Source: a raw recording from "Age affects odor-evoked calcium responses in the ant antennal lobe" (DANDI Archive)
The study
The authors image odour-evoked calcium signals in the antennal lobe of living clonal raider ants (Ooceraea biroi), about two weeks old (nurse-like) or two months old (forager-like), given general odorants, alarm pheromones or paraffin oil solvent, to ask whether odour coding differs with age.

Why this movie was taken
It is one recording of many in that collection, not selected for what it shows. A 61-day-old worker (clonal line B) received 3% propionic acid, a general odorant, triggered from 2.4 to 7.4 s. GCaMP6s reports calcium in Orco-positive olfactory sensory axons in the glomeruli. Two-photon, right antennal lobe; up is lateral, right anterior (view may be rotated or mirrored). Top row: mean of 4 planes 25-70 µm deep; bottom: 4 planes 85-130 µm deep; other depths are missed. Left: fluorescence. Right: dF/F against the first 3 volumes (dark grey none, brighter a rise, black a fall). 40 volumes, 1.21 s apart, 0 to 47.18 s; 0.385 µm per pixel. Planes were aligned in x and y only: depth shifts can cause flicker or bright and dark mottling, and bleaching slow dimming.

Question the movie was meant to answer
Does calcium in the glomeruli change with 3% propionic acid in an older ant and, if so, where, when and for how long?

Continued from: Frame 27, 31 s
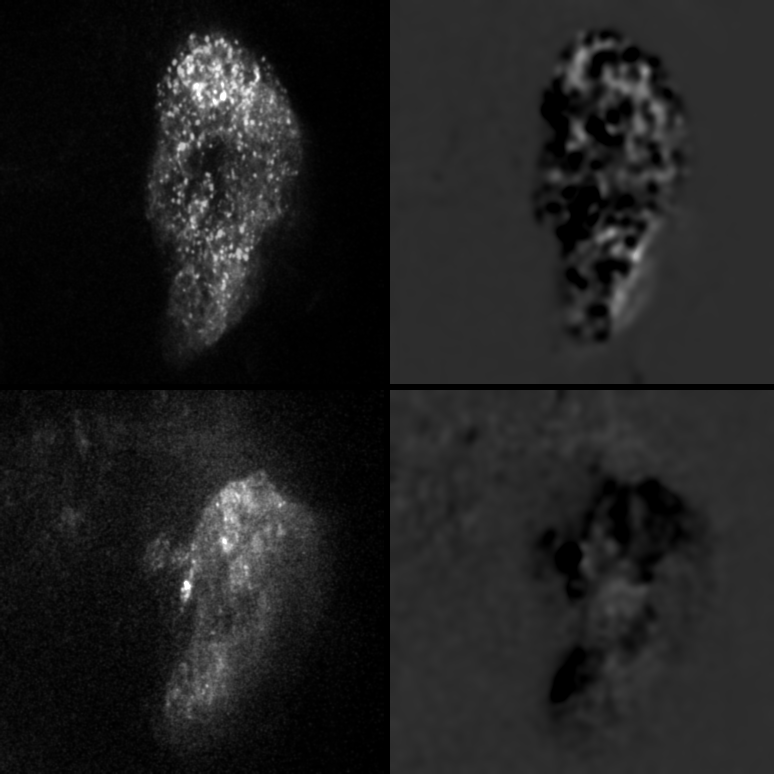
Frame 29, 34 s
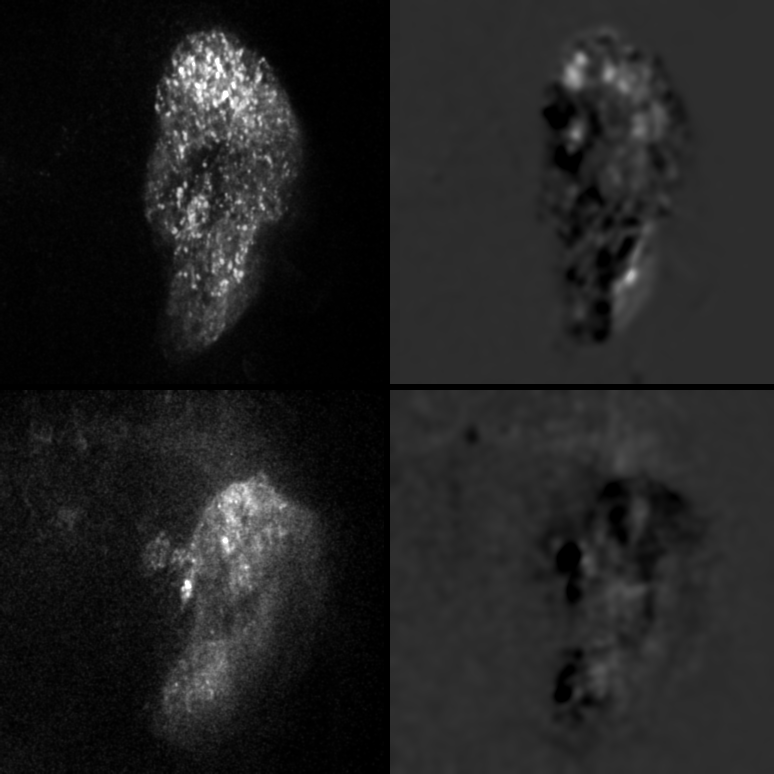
The antennal lobe is recovering from the fifth jolt more gradually than before, and with the mottling gone its compact shallow rises stand out, nearly 27 s after the pulse. At 34 s the two lateral patches are about 37% and 41% above baseline, the anterior lateral one about 20% and the posterior one about 55%. They have built up over many volumes in fixed, glomerulus-sized places, and the steadier propionic acid recording of this ant has rises at the matching sites by this time, so slow calcium elevation is likelier than displaced terminals.

The shallow terminals became denser by 33 s and fully drawn out by 34 s. At depth, falls over the lateral end and medial tip lifted over both volumes. This was probably a slower slide back, or a rebound caught partway.

The deep central rise has thinned from a broad patch to a faint streak, so it fails as slow calcium entry. A weak rise has returned at the medial tip beside its posterior fall, and the fall in the neighbouring cluster persists, both suggesting a lasting offset.

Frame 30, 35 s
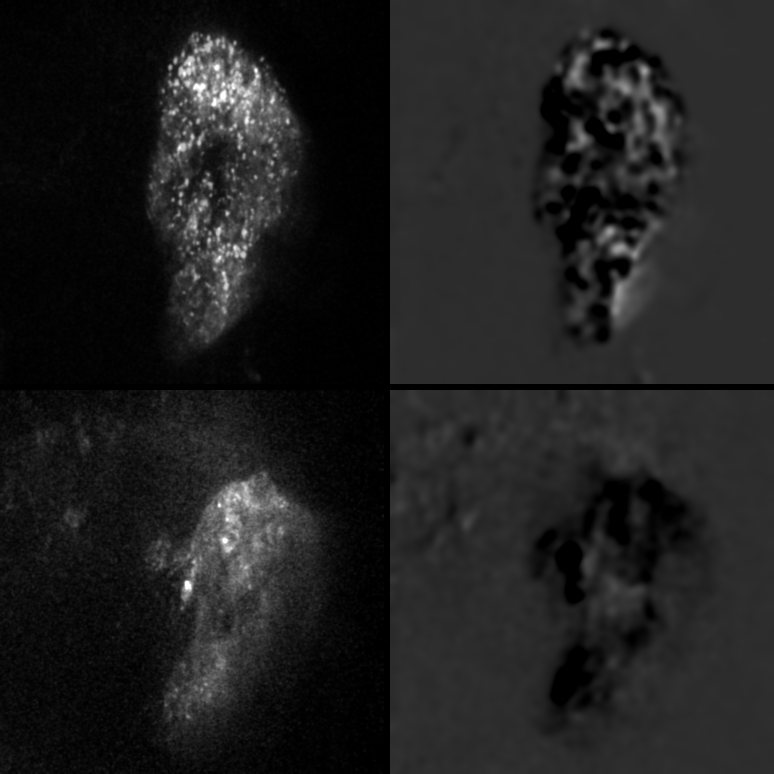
The antennal lobe has jolted a sixth time, nearly 28 s after the pulse, fragmenting the compact shallow rises without erasing them. Within one volume the shallow terminals again became sparser, rounder dots around a sharper core, about 3.6 s after the fifth jolt, so the movement recurs but at uneven intervals. The lateral patches have broken into mottling and dropped to roughly 8 to 15% above baseline, and the posterior one to about 36%. Displacement carries part of each bright patch out of the sampled planes, so a brief loss here does not argue against raised calcium.

At depth, falls spread over the lateral end, the neighbouring cluster and the posterior side of the medial tip, while dark-bright pairs reappeared outside the lobe. That shared shift favours displacement over inhibition of axons. The deep falls had been lifting until now, so my suggestion that displacement builds at depth first does not hold for every jolt.

The medial tip's rise is nearly gone. The deep central rise has broadened again as the tissue moved, which suggests that it follows position rather than calcium.

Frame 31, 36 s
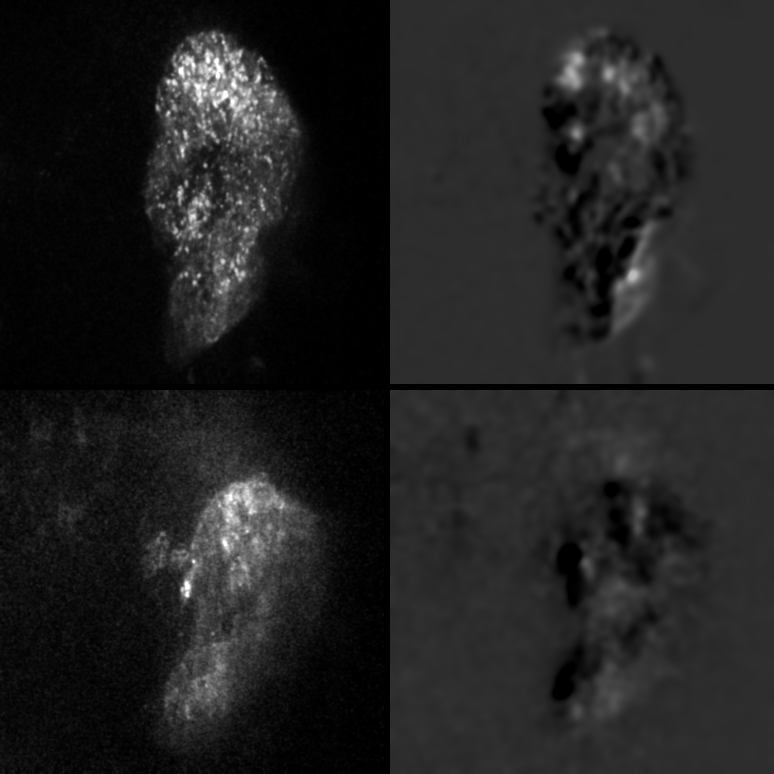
The antennal lobe has sprung back within one volume of the sixth jolt, and about 29 s after the pulse its compact shallow rises return at full strength. The two lateral patches are both a little over 40% above baseline, the anterior lateral one about 20% and the posterior one about 64%. Each calm volume brings them back in the same places, and the lateral ones have climbed over successive returns, so a mere resting offset is less likely than slow calcium elevation in particular axons.

The shallow terminals are dense and drawn out again as most mottling clears, and falls have lifted from much of the deep lateral end. This rebound is faster than the one after the fifth jolt, so recovery speed varies, or volumes 1.21 s apart catch it at different stages.

The shallow anterior medial strip behaves differently: it holds a brighter point and ends sharply against falls on its inner side, as expected if medial neuropil has slid anteriorly past its baseline border. At depth, the medial tip again shows a weak rise beside its posterior fall, and the neighbouring cluster's fall persists.

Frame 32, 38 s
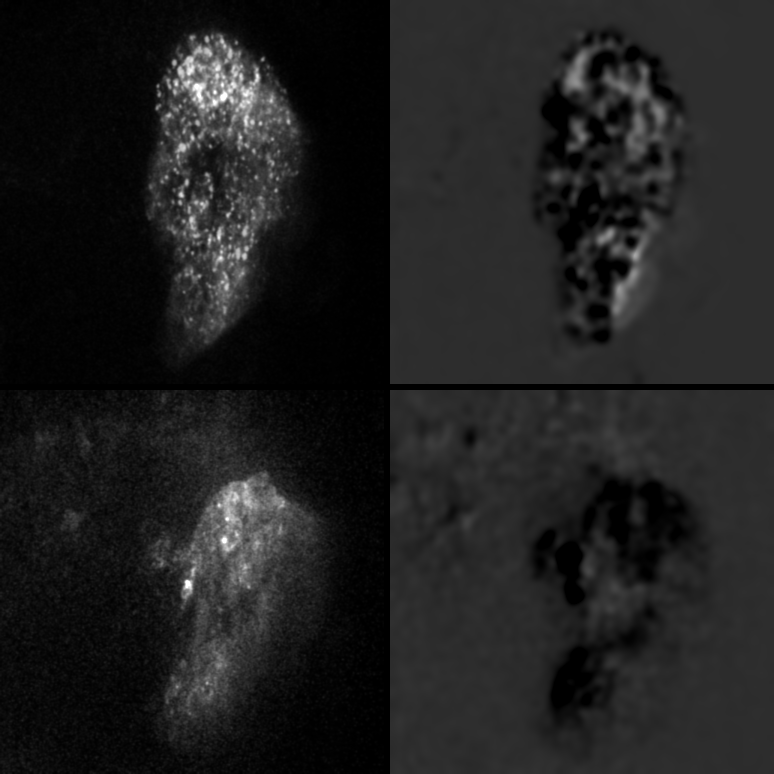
The antennal lobe has jolted a seventh time, about 30 s after the pulse, and its compact shallow rises are only partly disrupted. The lateral patches are broken up but remain about 14 to 26% above baseline, and the posterior one about 34%. Their outlines change because terminals have moved, yet brightness above baseline during a displacement that once darkened these sites fits a lasting calcium elevation beneath the movement.

Shallow terminals again became sparser, rounder dots around a sharper core within one volume, only about 2.4 s after the sixth jolt. The movements now seem more frequent, perhaps because the ant is more active, although a faster rhythm sampled every 1.21 s could also give uneven intervals.

At depth, falls have deepened over the lateral end, spread through the neighbouring cluster, and replaced the medial tip's rise, while a dark-bright pair has reappeared outside the lobe. This favours displacement over inhibition of axons. The deep central rise persists weakly, without growing.

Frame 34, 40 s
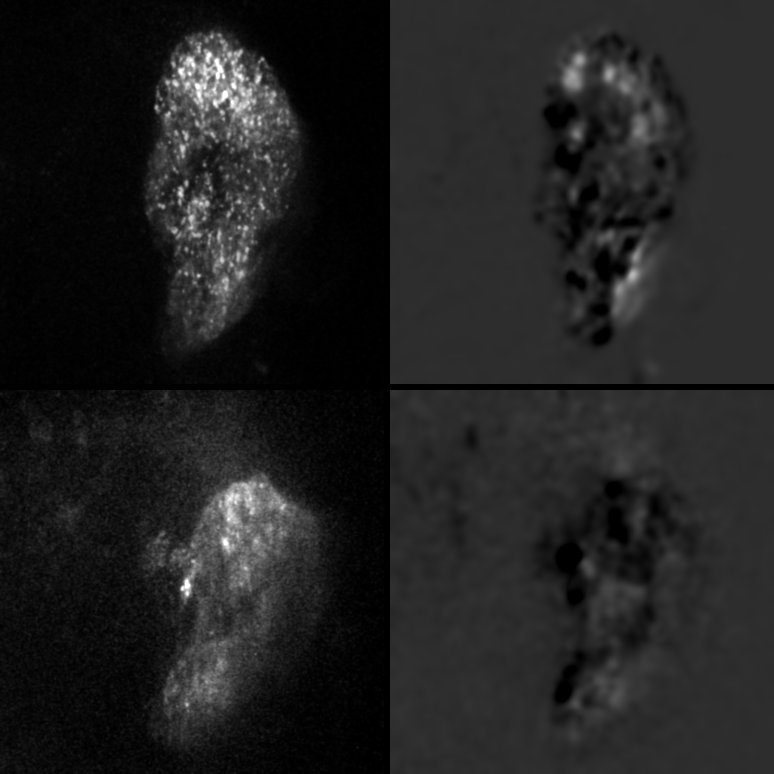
The antennal lobe has recovered from the seventh jolt in two steps, and nearly 33 s after the pulse its compact shallow rises are whole again. The two lateral patches are just under 40% above baseline, the anterior lateral one about 23%, its highest so far, and the posterior one about 51%. Such slow, lasting elevation in fixed places favours raised calcium in a few sets of axons over newly displaced terminals.

At 39 s the shallow terminals were still sparse, round dots around a sharp core, yet falls had already lifted from much of the deep lateral end and medial tip. The shallow terminals became dense and drawn out only by 40 s. Depths scanned at different moments probably caught different phases of one movement, although the tissue may also deform unevenly.

A deep medial rise has returned beside its posterior fall, as after earlier jolts. The deep central rise strengthened at 39 s and persists, ending abruptly against lateral falls. Sustained calcium cannot be excluded there, but this straight border and the patch's earlier thinning and broadening with movement make residual misalignment likelier.

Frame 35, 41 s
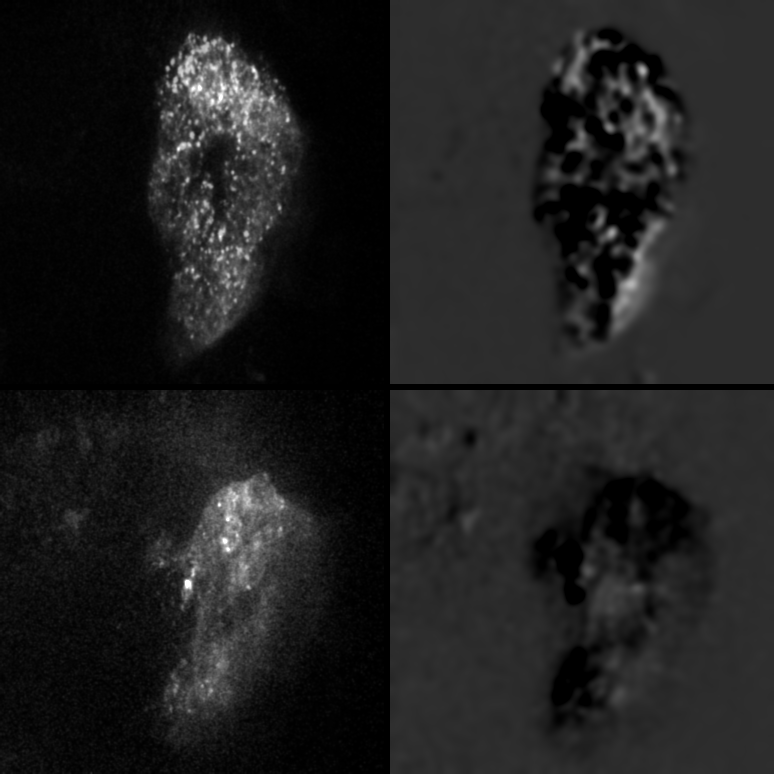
The antennal lobe has jolted an eighth time, nearly 34 s after the pulse and about 3.6 s after the seventh jolt began, the strongest departure from its starting pattern in the movie so far. Within one volume the shallow terminals again became sparser, rounder dots around a sharper core, and falls spread across most of the shallow neuropil. Of the compact shallow rises, the patch nearest the lateral tip's posterior side, the anterior lateral patch and the posterior one stay about 12 to 20% above baseline as a broken mesh, while the middle lateral one is lost for this volume.

At depth, falls again cover the lateral end, the neighbouring cluster and the posterior side of the medial tip, where the weak rise has mostly gone. Some deep terminals now also look like rounder, more distinct dots, and a dark-bright pair has returned outside the lobe. Inhibition of axons would explain none of this rearrangement.

The anterior medial strip has lengthened along its border, as expected of an edge shift. The deep central rise persists, but its straight border has softened as the tissue moved, so residual misalignment remains likelier than sustained calcium elevation there.

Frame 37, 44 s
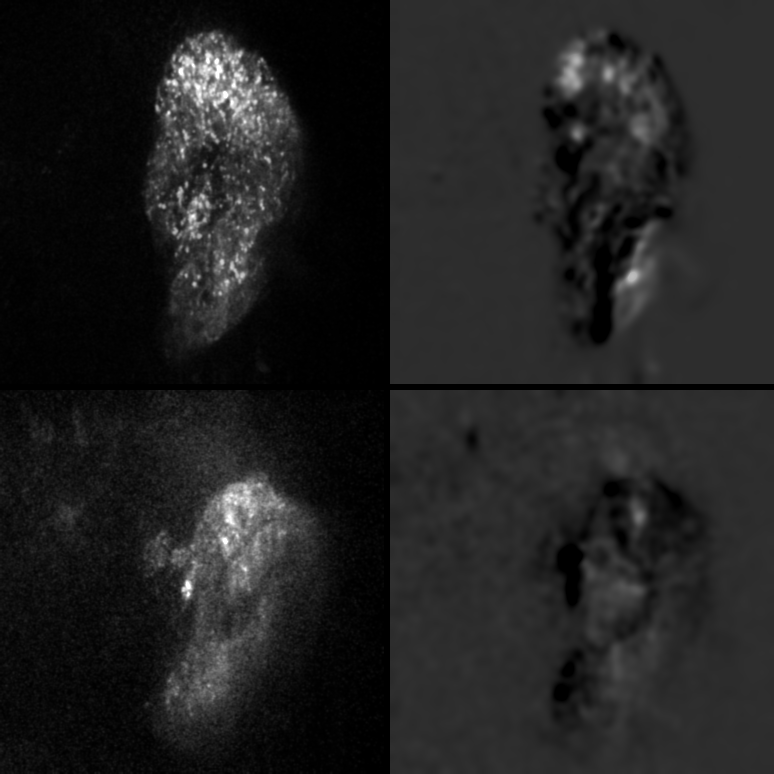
The antennal lobe is recovering from the eighth jolt over two volumes, as it did after the fifth, and about 36 s after the pulse its compact shallow rises have returned. By 44 s the lateral patches are about 42%, 38% and 22% above baseline and the posterior one about 57%, as high as at earlier calm moments. Their survival of the largest displacement supports lasting calcium elevation in particular axons.

At 42 s the shallow terminals were denser but still partly dot-like; by 44 s they are drawn out and most mottling has cleared. Falls at the deep lateral end and medial tip lifted mainly in the second volume, so this time shallow and deep neuropil recovered roughly together. The bright point in the anterior medial strip now faces a continuous fall on its inner side, which instead fits a repeated resting offset.

A faint streak in the deep lateral end has brightened between falls, probably displaced terminals, though brief axon activity is possible. The deep central rise has regained a sharp border as the tissue settled, so its outline still follows position, but its persistence since 39 s leaves slow calcium elevation open.

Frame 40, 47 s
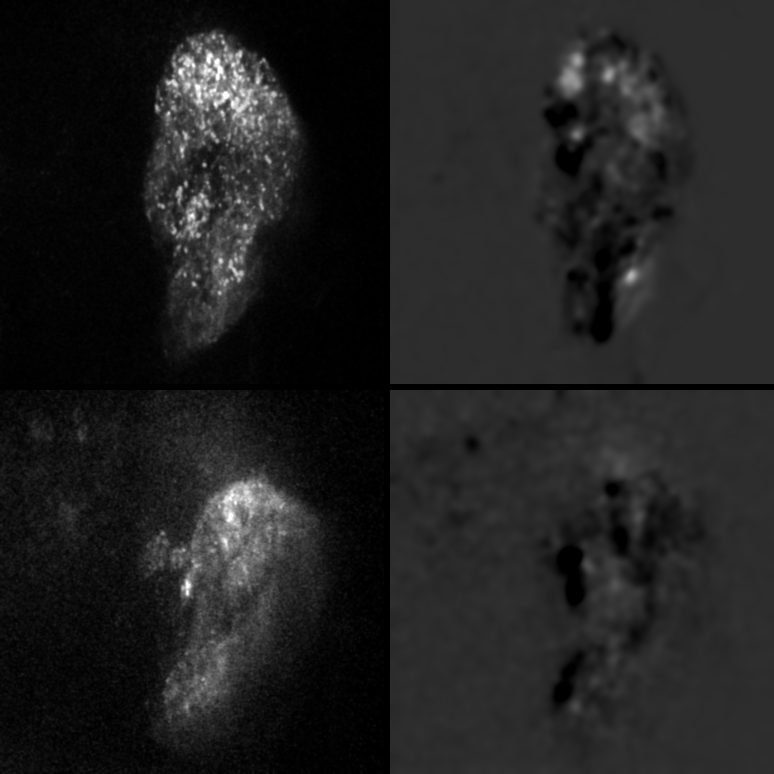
The antennal lobe has stayed comparatively still to the end of the recording, and nearly 40 s after the pulse four compact shallow rises remain, with little decline. The lateral patches are still about 34%, 36% and 23% above baseline and the posterior one about 49%. Persisting while the tissue is still, in places that also brighten in another propionic acid recording of this ant, they are probably slow calcium elevations in a few sets of Orco-positive axons. Their late start leaves open what drives them.

No ninth jolt appears in the 6 s since the eighth, so the faster pace suggested at 38 s did not last. The shallow terminals remain dense and drawn out. The deep central rise faded unevenly during this calm, and the streak in the deep lateral end weakened. The shallow anterior strip has shrunk towards its bright point as falls beside it eased, consistent with partial realignment. The neighbouring cluster's fall remains.

Repeated displacement dominates the movie and could have masked a brief response during the odour. Orco-negative inputs, perhaps including acid-sensing ionotropic-receptor neurons, would be unseen.

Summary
The antennal lobe is the ant's first olfactory relay. Orco-positive sensory axons end in its glomeruli, and calcium entering their terminals should brighten GCaMP6s in compact patches. At rest (0 s), terminals were speckled in the shallow planes and dimmer, with a few intense patches, at depth.

During the pulse (2.4 to 7.4 s), rises near 4 s followed tissue borders beside falls; the deep medial patch had nearly faded by the end. At 8, 16, 22, 28, 31, 35, 38 and 41 s, shallow terminals became sparser, rounder dots as dF/F broke into mottling, then regained their denser pattern within one or two volumes. Deep falls often accompanied this, and structures outside the lobe sometimes shifted. This is whole-tissue movement of unknown source, not firing or inhibition.

Beneath the jolts, compact shallow rises built up slowly: one on the posterior flank from 11 s, two in the lateral neuropil from 19 s and a weaker anterior lateral one from about 27 s. At 47 s they were still about 23 to 49% above baseline.

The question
Calcium probably did change, but late. These patches, about 4 to 10 µm across, began roughly 3.5, 12 and 20 s after the pulse and lasted to the end of the recording. Alone, this movie could not separate them from displaced terminals. A second propionic acid recording of the same ant, steadier after 4 s, rises at the same four places with similar timing and size; an ethylpyrazine recording of this ant does not. Across the lateral shallow lobe, the late change correlates 0.79 with the repeat and 0.33 with ethylpyrazine. Two other 61-day-old ants given propionic acid also developed late, lasting compact shallow rises.

A fast response during the odour was not convincing: the deep medial patch came with displacement, and similar rises recurred later. It could have been masked, or lie in unsampled depths or Orco-negative axons. Without a solvent trial, the cause of the slow rises is not proved. One ant cannot show an effect of age.

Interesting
1. The slow rises start seconds after the valve closes and do not decay. Lingering vapour, slow modulation of the terminals or repeatable spontaneous activity could explain this (moderate confidence that they are calcium, lower that odour causes them). Paraffin oil trials, a measured odour plume, longer recordings and a calcium-independent fluorophore with three-dimensional alignment would separate these.

2. The jolts clustered: about 6 to 7 s apart at first, 2.4 to 3.6 s apart from 28 to 41 s, then absent. This could reflect muscle, gut or haemolymph-pumping activity. I am confident of the movement, but not of its rhythm, given 1.21 s sampling. Fast single-plane imaging with video of the body would test the source.

3. One bright structure in the cluster beside the deep lobe had dimmed by about 20% at 8 s and by over 40% at 47 s, while its neighbour dimmed less. Lasting displacement is likeliest; falling calcium or bleaching is possible (low confidence). A depth stack before and after recording would show whether it moved.

